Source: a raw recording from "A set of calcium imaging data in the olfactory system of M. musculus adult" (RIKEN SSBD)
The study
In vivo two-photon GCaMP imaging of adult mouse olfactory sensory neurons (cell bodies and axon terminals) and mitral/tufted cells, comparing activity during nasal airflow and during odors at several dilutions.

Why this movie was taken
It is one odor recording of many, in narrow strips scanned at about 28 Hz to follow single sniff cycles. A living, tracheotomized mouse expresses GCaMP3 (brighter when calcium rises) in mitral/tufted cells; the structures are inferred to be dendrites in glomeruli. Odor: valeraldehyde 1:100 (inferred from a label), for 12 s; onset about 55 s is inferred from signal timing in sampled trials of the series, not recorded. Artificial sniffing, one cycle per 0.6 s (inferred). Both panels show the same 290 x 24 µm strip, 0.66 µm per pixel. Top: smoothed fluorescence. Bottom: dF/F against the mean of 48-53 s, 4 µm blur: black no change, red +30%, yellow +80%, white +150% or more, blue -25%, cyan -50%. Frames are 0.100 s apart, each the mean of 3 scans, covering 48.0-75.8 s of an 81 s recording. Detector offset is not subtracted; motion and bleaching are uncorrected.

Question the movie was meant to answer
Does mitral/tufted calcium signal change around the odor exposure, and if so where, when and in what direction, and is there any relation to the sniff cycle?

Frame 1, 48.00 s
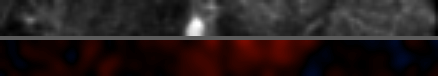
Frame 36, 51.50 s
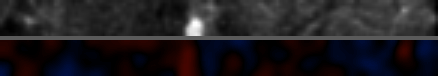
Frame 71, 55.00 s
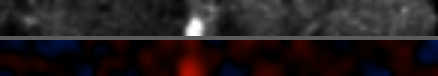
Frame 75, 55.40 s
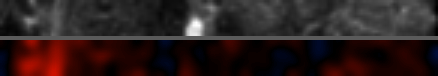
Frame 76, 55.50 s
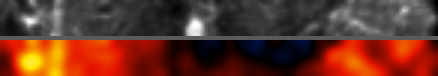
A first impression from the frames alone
One airflow-following territory is suppressed by odor, keeps a weakened rhythm at the same phase, then overshoots for about three sniffs. Seen: this territory pulses by about 6% with each sniff before odor. It sinks within about 0.1-0.5 s of the first group's excitation to about -10 to -13%, and about half its rhythm remains. It then recovers and climbs over successive sniffs to about +20-25% at 68.4-68.9 s before relaxing. The pulsing, suppressed and overshooting areas broadly share one border with the curved processes. The mean falls below most pre-odor troughs, so more than the sniff-driven part is removed. Suppression becomes shallower from about 64 s, and the territory is near baseline by 67.2 s, before the first group's next burst fails. Established: bulbar interneurons can suppress mitral/tufted cells, and airflow can drive sensory neurons. Inference: lateral inhibition followed by rebound is one reading. Valeraldehyde reducing the airflow response inside this glomerulus's own sensory neurons is another, and release from that could also overshoot.

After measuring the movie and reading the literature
Odor dims a sniff-driven patch, which then rebounds
In four of four recordings of one mouse brain patch that pulses with each artificial sniff, the patch dimmed and pulsed more weakly during an odor and was brighter than before for about two seconds afterwards, although that rebound clearly belonged to this patch alone in only two of the four.

What could not be tested comes first. There is no blank-odor trial, no airflow trace, no image of the sensory terminals and no calcium-insensitive channel, so the cause is open. All four recordings appear to show one field and one odor: four trials of one patch.

Between two odor-excited areas lies mitral/tufted neuropil that brightens with each artificial sniff before odor, at 1.67 Hz and about 5% amplitude, while the area to its right hardly pulses. When the odor arrives the neighbours brighten and this patch falls over two to three sniffs. In the main movie it stays about 6% below baseline with half its rhythm. The dip occurs in 4 of 4 trials (-5.8, -6.6, -7.6, -11.8%) and the rhythm weakens in 4 of 4 (49, 53, 44, 32% kept). The dip has the shape of the sniff-driven patch in 4 of 4 (map correlations -0.77 to -0.90).

The rebound is less secure. The patch is brighter than in any pre-odor cycle after odor in 4 of 4, but the check for locality divides the trials. It is clearly confined to this patch in the main movie and in 28, weaker in 27, and not local in 26, where the dark gap beside it rises more and the field has shifted. The build-up over successive sniffs occurs in the main movie only. The rhythm's timing is nearly but not exactly kept: a lag of 10 to 19 degrees in all four, beyond two errors in three.

Processing could shape some of this. The 4 µm blur mixes light across borders, and the ROI touches the edge of the excited curved process, which would make the dip look shallower and the rebound larger. The un-subtracted offset makes percentages too small. Averaging to 0.1 s weakens the rhythm slightly but does not create it, and the 48-53 s baseline is common to all frames. None of these makes a dip that follows the sniff-driven patch in four trials. Axial focus is not excluded.

Reduced excitatory drive to the glomerulus is my first choice, supported by dual imaging of glutamate and calcium elsewhere, though the small lag is not what simple scaling predicts. Lateral inhibition with rebound is nearly as likely, and a flow change at odor switching remains possible.

The nearest opened paper, PMC13066794, already describes rebound of suppressed glomeruli after odor; suppression and airflow drive are also in print. The likely source, Iwata and colleagues 2017, was not available and may plot this field. What is left is a sniff-resolved example.

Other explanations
1. Lateral inhibition from co-excited glomeruli plus rebound, about 35%. For: simultaneous excitation next door; the rebound starts near the end of the neighbour's bursts; rhythmic inhibition could add a small lag (inference); PMC13066794 suggests release of circuit inhibition. Against: overshoot does not track dip depth (26 dips most, does not overshoot most; n=4, one field); PMC8059884 found little evidence for this kind of suppression.
2. Odor-line switching changes nasal airflow, about 12%. For: would act mainly on an airflow-driven patch; no blank or flow record. Against: sniff frequency continues, and in 26 the mean falls by 11.8% with a 7.6% rhythm, more than losing the pulses alone would give unless there is an airflow-driven tonic part.
3. Motion, focus or scattered light: under 5% for the dip, about 20% for a large share of the overshoot. For: in 26 the dark gap rises more than the patch, the field shifts 0.9 pixel, and bright-body texture correlation drops to 0.90; the left group's tail overlaps the overshoot in time in all four; subtracting 20% of the left signal leaves +6.4, +7.1, +1.9, +5.4% (30, 28, 27, 26). Against: the left group is much brighter during odor, when the patch is dim; texture of the body stays at 0.96-0.99 in 30, 28 and 27 and patch sharpness changes little; predicted shift effects are small. Axial focus is not excluded. The bright body dims slowly (-7 to -13% late), so bleaching or drift exists, but it is downward and not reversed at offset.

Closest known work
Nearest opened: PMC13066794. Same: mouse mitral/tufted glomerular calcium, ON and OFF responses anticorrelated, and its Discussion names rebound excitation of glomeruli after suppression during odor. Differs: GCaMP6f populations, 5 s odors, no single-sniff rhythm or phase in the passages read.
PMC8059884 (opened): suppressed mitral/tufted calcium with reduced glutamate signal; no post-odor overshoot in the passages read.
PMC13116878 (opened): airflow-driven basal glomerular activity, and graded decreases by odor; slow ratiometric imaging.
PMC7335155 (opened): antagonism and inhibition in sensory neurons; odor mixtures.
PMC11908152 (opened): suppressed mitral/tufted glomeruli, modelled with interglomerular inhibition.
PMC7378796 (opened): sniff-locked sensory and mitral/tufted calcium.
PMC6474342 (tried, not open). Iwata 2017: not available.
Left as new: only the sniff-resolved combination in one airflow-driven patch.

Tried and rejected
- Overshoot that climbs sniff by sniff: 1 of 4.
- Overshoot confined to the sniff-driven patch in every trial: fails in 26, weak in 27.
- Overshoot scales with dip depth: not seen, n=4.
- Suppression shallower from 64 s: not sustained.
- Exact phase identity: small lag, beyond two errors in 3 of 4. This replaces the first estimate (-11 to -25 degrees), which did not correct clock drift.
- Lateral motion as the cause of rhythm or dip: predicted effect too small. Its first attempt in a check failed on a software argument.
- Left-group light as the residual rhythm: it leads by about 100 degrees in 30, and its leakage would give a lead, not the lag seen (inference).

